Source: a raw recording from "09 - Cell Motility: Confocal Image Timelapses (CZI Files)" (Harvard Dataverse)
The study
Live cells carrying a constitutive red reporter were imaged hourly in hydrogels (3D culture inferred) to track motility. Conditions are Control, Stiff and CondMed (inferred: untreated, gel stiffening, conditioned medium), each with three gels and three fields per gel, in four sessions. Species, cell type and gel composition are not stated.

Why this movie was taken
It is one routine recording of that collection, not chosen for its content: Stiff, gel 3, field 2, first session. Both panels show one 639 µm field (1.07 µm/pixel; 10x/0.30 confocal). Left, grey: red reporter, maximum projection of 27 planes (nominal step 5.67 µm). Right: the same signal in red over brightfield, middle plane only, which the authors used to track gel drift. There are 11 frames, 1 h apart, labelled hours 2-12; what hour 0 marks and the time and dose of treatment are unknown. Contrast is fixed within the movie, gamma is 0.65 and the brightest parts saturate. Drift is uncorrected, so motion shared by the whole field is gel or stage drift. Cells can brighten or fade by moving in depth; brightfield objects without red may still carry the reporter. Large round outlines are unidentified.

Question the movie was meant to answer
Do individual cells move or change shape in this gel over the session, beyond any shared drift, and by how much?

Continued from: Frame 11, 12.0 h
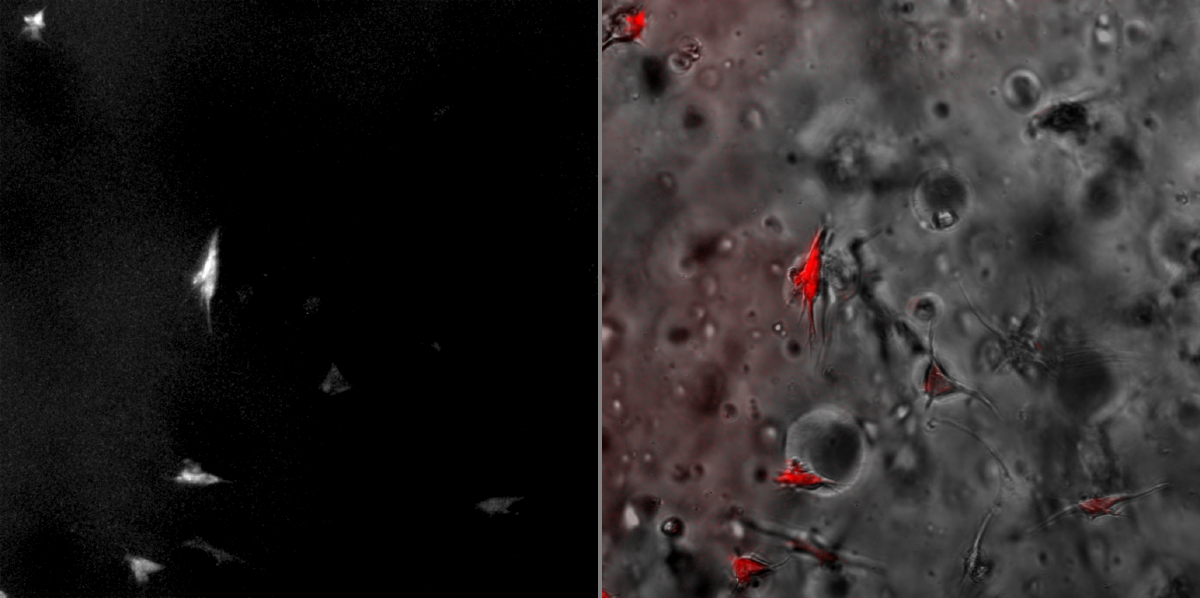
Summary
Cells embedded in a hydrogel probably move by extending actin-driven protrusions, gripping the matrix, pulling with actomyosin and releasing the rear; none of these molecules is labelled here. In this gel the cells mostly perform the first steps without visible travel. The bright spindle cell holds both main tips from 2 to 12 h while its side protrusion swings and a short lower prong fades (9 h). The triangular cell loses a right-hand branch by 4 h, re-extends a lower-left process at 6 h along a path already faint at 2-4 h, pulls in its stout right-hand process by about 15 µm at 9 h, restores it by 12 h, and has reduced the lower-left one to a stub by then. The weakly labelled upper right cell collapses by 3 h from roughly 135 µm. Its upper right taper then comes and goes (present at 5, 9, 10 and 12 h), while its left taper lasts from 7 to 11 h. Its body stays put, and it never regains its initial span. The upper left cell pushes out a side arm (6, 11 h) and pulls it back, and the wedge changes modestly at 12 h. No division or clear death is seen among the cells followed. Probably the cells differ in how long their adhesions hold.

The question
The movie answers largely. Comparing 2 and 12 h, cells and gel features share a drift of about 4-10 µm, largest toward the upper left; beyond it, the five brightest bodies move no more than about 2-3 µm. Shape does change: edges typically by 5-30 µm, and the upper right cell's span between about 70 and 135 µm. Few cells are bright enough to track, brightfield covers one plane, the projection hides axial movement, and hourly sampling misses fast cycles. In one control field of the same session, measured the same way, bodies also stayed within about 4 µm of the gel, so anchoring here need not come from stiffening. One field per condition cannot settle the effect.

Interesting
1. The upper right cell extends and retracts tapers from both ends, partly independently. This could mean unstable adhesion or unstable polarity. I am fairly confident of the reshaping, less of the mechanism, because tilt could contribute. Imaging actin and adhesion markers in 3D every few minutes, with and without myosin inhibition, would test it.

2. A fine strand runs from the triangular cell's apex toward the small rounded, weakly labelled object above it, and is visible throughout from 2 to 12 h. Its persistence makes a chance focus effect unlikely. It could be a stable cell-cell contact, a process anchored in the gel or a strand of gel under tension. Confidence is good for the strand, low for its identity. A membrane label, z-stacks and bead-based strain mapping would distinguish these.

3. The bright inclusion in the round body above the triangular cell changes position and appearance (2, 7, 12 h), suggesting a loose particle or cell in a fluid cavity. Confidence is moderate for movement, low for identity. Nuclear and viability dyes, plus a cell-free gel, would test it.

